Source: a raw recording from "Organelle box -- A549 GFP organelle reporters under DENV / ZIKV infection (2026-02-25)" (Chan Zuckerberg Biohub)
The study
Live A549 human lung adenocarcinoma cells, each well carrying one GFP-tagged organelle marker, were imaged in 3D every 6 h on a spinning-disk confocal in two uninfected wells, one Dengue-infected well and one Zika-infected well. The collection lets organelle markers be compared with and without infection.

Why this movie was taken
It is one field of an uninfected control, well A2, not chosen for what it shows. Left: GFP-tagged MAP1LC3B, a marker for autophagosomes, as a maximum projection that may not span the full cell depth, reduced in size, gamma 0.7; the brightest parts can saturate. Right: label-free phase, one plane, reconstructed from brightfield. 0.352 µm per pixel. Four frames, at 0, 6, 12 and 18 h after the first; filming began a few hours after virus was added to the infected wells. The caption says 'Frames with no cells in focus, shown black: 2'; whether this is a count or a frame number is unclear. Cells can move, divide or detach unseen between frames. Contrast is fixed; bleaching, drift and focus are uncorrected. Fields of one well may overlap and are not independent replicates.

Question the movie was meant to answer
What do the MAP1LC3B signal and the cells' shape, number and arrangement look like without virus, and do they change over 18 h?

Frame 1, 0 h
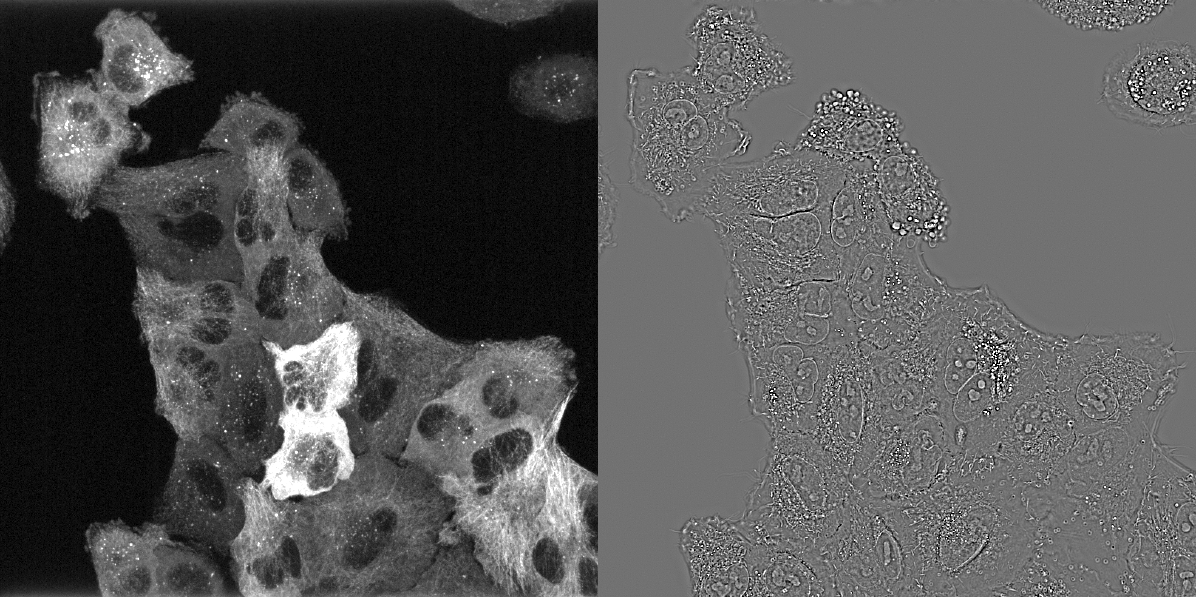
A549 cells, an epithelial line from a lung tumour, are growing here as a cohesive island with free edges and a few outlying cells, and GFP-MAP1LC3B reports their autophagy machinery. From other work, soluble LC3B is conjugated to phosphatidylethanolamine on forming autophagosomes, which engulf cytoplasm and fuse with lysosomes. Diffuse signal is therefore mostly the unlipidated pool, while puncta are candidate autophagosomes, though aggregates or LC3 on other membranes can look alike. Puncta number cannot separate faster formation from slower degradation. Dengue and Zika can alter this pathway, so this uninfected field provides a baseline.

At the start, most LC3B is cytoplasmic and nuclei are comparatively dark. Most cells carry scattered puncta, consistent with basal autophagy. Several also show fine filaments, densest toward some cell margins and crossing over nuclei in projection; LC3B was named for its association with microtubules, so these are probably microtubule-bound LC3B. Reporter level varies strongly: two adjoining cells are near saturation, probably from higher expression rather than more autophagy, and that hides puncta.

Phase shows well-spread, adherent cells with distinct nucleoli. Several have multiple or lobed nuclei, and a few, mainly at the island's edge, are packed with refractile granules, possibly lipid droplets or vacuoles. Uninfected cells are thus already heterogeneous.

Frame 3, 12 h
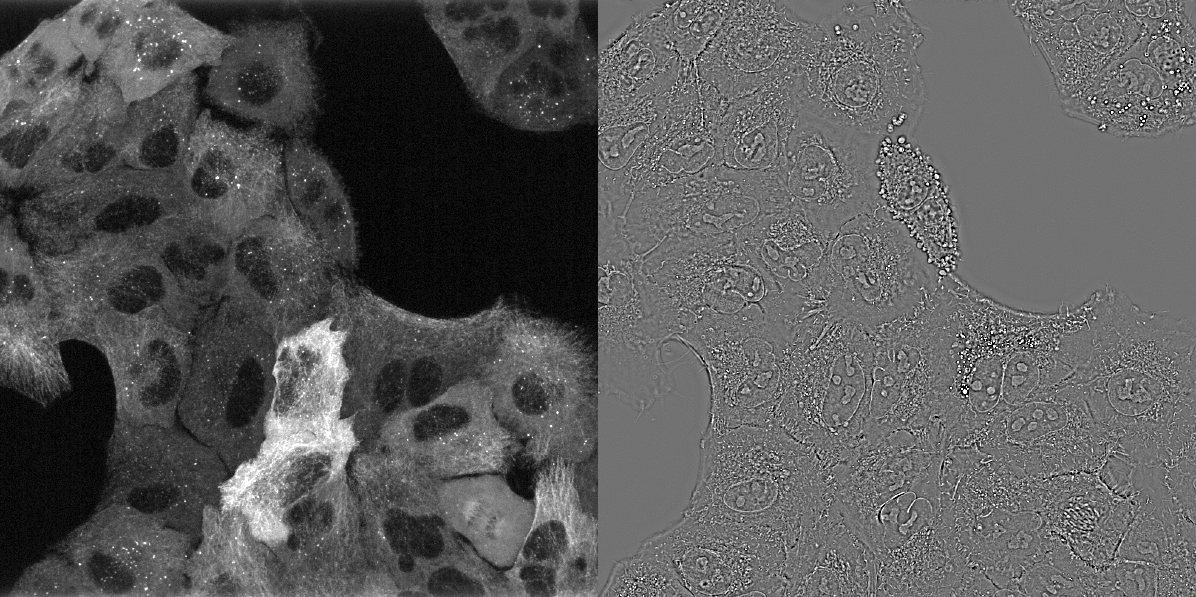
The epithelial island expands as cells spread, migrate and probably divide, so cover rises from about 58% to 78% of the field. A sheet now fills most of the open space on one flank, where only a small gap remains. The opposite gap also narrows, bordered on its far side by a multinucleate group. With 6 h unseen, individual routes and the share due to division cannot be resolved. The free edges between neighbours curve smoothly inward, probably under actomyosin tension; in other epithelia such concave edges favour purse-string contraction (PMC12527913).

One cell near the lower edge is dividing, most likely in anaphase. Its dark nucleus has gone and LC3B fills it, except for two parallel dark plates about 7 µm apart, probably separating chromosomes that exclude the reporter. LC3B is brighter between the plates and toward each pole, perhaps on spindle microtubules, while gaps open around the cell.

The two strong expressers persist and have spread, their joint area up by nearly a fifth; less saturation now exposes more of their filaments, perhaps through thinning, lower expression or bleaching. Elsewhere puncta remain scattered and variable, with no field-wide rise, consistent with steady basal autophagy. Granule-packed cells also persist, one at the free edge and another just behind the concave margin, apparently viable.

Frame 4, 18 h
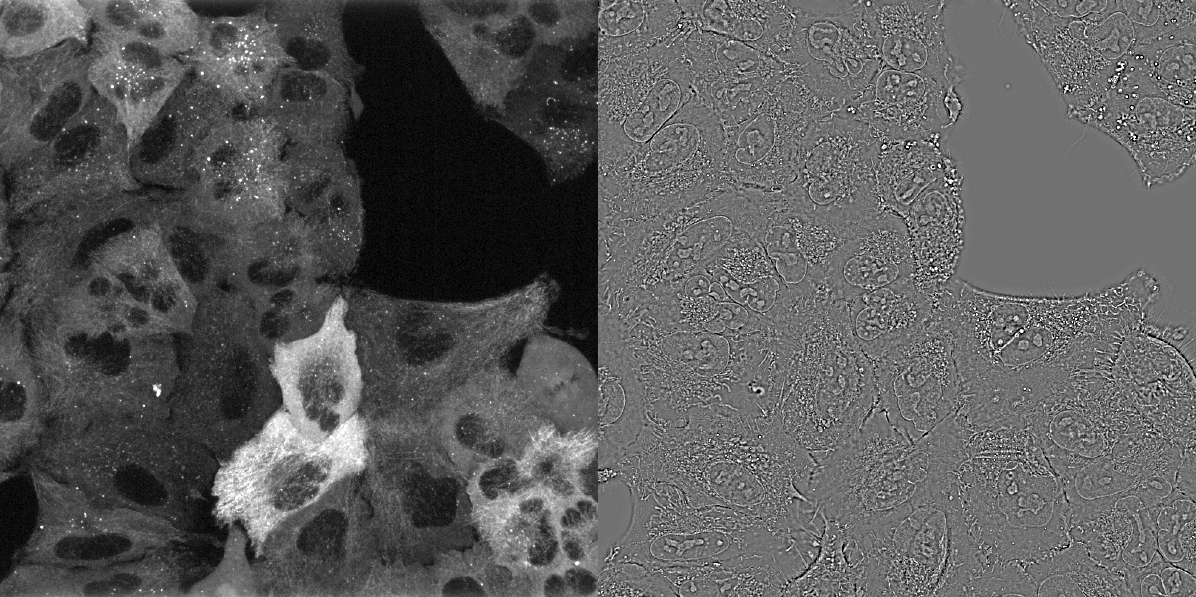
The sheet has nearly closed the small gap on one flank: neighbours now meet across it, leaving only a remnant near the lower corner. The wider gap stays open but loses about a fifth of its visible area as cells advance from both sides, and its lower margin stays concave, probably under tension. Crawling and spreading probably did most of the closing, though contractile edge tension or unseen divisions could contribute.

The anaphase cell cannot be traced to daughters. Another cell, beside the wide gap, is also in mitosis, most likely metaphase: it has even LC3B and no dark nucleus, and a single dark plate, probably aligned chromosomes, lies between two slightly brighter LC3B zones. LC3B-bright cells in two places contain clusters of small nuclei or lobes; faulty mitosis or failed cytokinesis could produce these, but their origin was not filmed.

Of the strong expressers, the upper has turned mostly diffuse while the lower keeps dense filaments, suggesting that LC3B's microtubule association varies between cells. Bright puncta concentrate in a few upper cells, which hold about 40% of the punctate signal in 14% of the cell area, without a field-wide rise. One new, very bright LC3B clump matches a compact phase body, perhaps an aggregate or fluorescent debris rather than an autophagosome.

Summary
GFP-MAP1LC3B reports a mostly diffuse cytoplasmic pool of autophagy protein, with scattered puncta that probably include autophagosomes supplied by basal autophagy. At 0 h the A549 cells form a cohesive island with open space on both flanks, dark nuclei, uneven reporter levels and, in some cells, LC3B filaments that are probably microtubule-bound. By 12 h the cells have spread into a sheet over most of one flank. By 18 h neighbours meet across the remaining small gap, while the wider gap narrows but stays open behind a concave margin, probably under actomyosin tension. Cover rises from about 58% to 78% to 86% of the field. Migration, spreading and division could all contribute, but the 6 h steps hide routes and lineages, and the 6 h frame is black. A cell probably in anaphase at 12 h and another probably in metaphase at 18 h show that the population is dividing. Two strong expressers persist side by side throughout. Puncta vary between cells without a field-wide rise, which fits steady basal autophagy but does not measure flux.

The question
This movie answers it partly. Without virus, LC3B is mainly cytoplasmic, with sparse to moderate puncta, filaments in some cells and large differences in expression (0, 12 and 18 h). Puncta at least twice their local background stay near 11 per 1,000 µm² of cell area; counts by absolute brightness fall as the reporter dims by about a fifth, so neither shows a rise. By 18 h, however, bright puncta concentrate in a few upper cells and one very bright clump has appeared. The arrangement changes most: a ragged island becomes a sheet that nearly closes one gap (0 to 12 to 18 h). Cells remain spread and adherent, and more nuclei occupy the field, but immigration and division cannot be separated. Two other uninfected fields, one from the second well, also fill in over 18 h without a rise in puncta density. With no flux measurement and so few fields, stable autophagy or typical control behaviour cannot be established.

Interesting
1. LC3B forms filaments in some cells. In the strong expressers they show over the nuclei at 0 h, where signal is not saturated, and more widely at 12 h; by 18 h the lower cell keeps them while the upper is mostly diffuse. Microtubule binding may depend on expression or cell state. Moderately sure of microtubules, unsure of regulation. Test: co-label tubulin, apply nocodazole, and compare lipidation-deficient LC3B and endogenous LC3B.

2. Multinucleate or lobed cells occur at 0, 12 and 18 h, so some predate filming. They could reflect failed cytokinesis or faulty chromosome segregation. Confident of abnormal nuclei, unsure of cause. Test: image DNA and membrane every few minutes, and compare with parental cells.

3. Refractile granules crowd several cells at or near free edges at 0 h, persist in several at 12 h and look somewhat less prominent by 18 h, without matching LC3B enrichment. They could be lipid droplets being consumed, or vacuoles. Low confidence, because focus and cell identity may change, and phase texture also weakens slightly in granule-poor areas. Test: BODIPY and LysoTracker with continuous tracking, then lipase or autophagy inhibition.

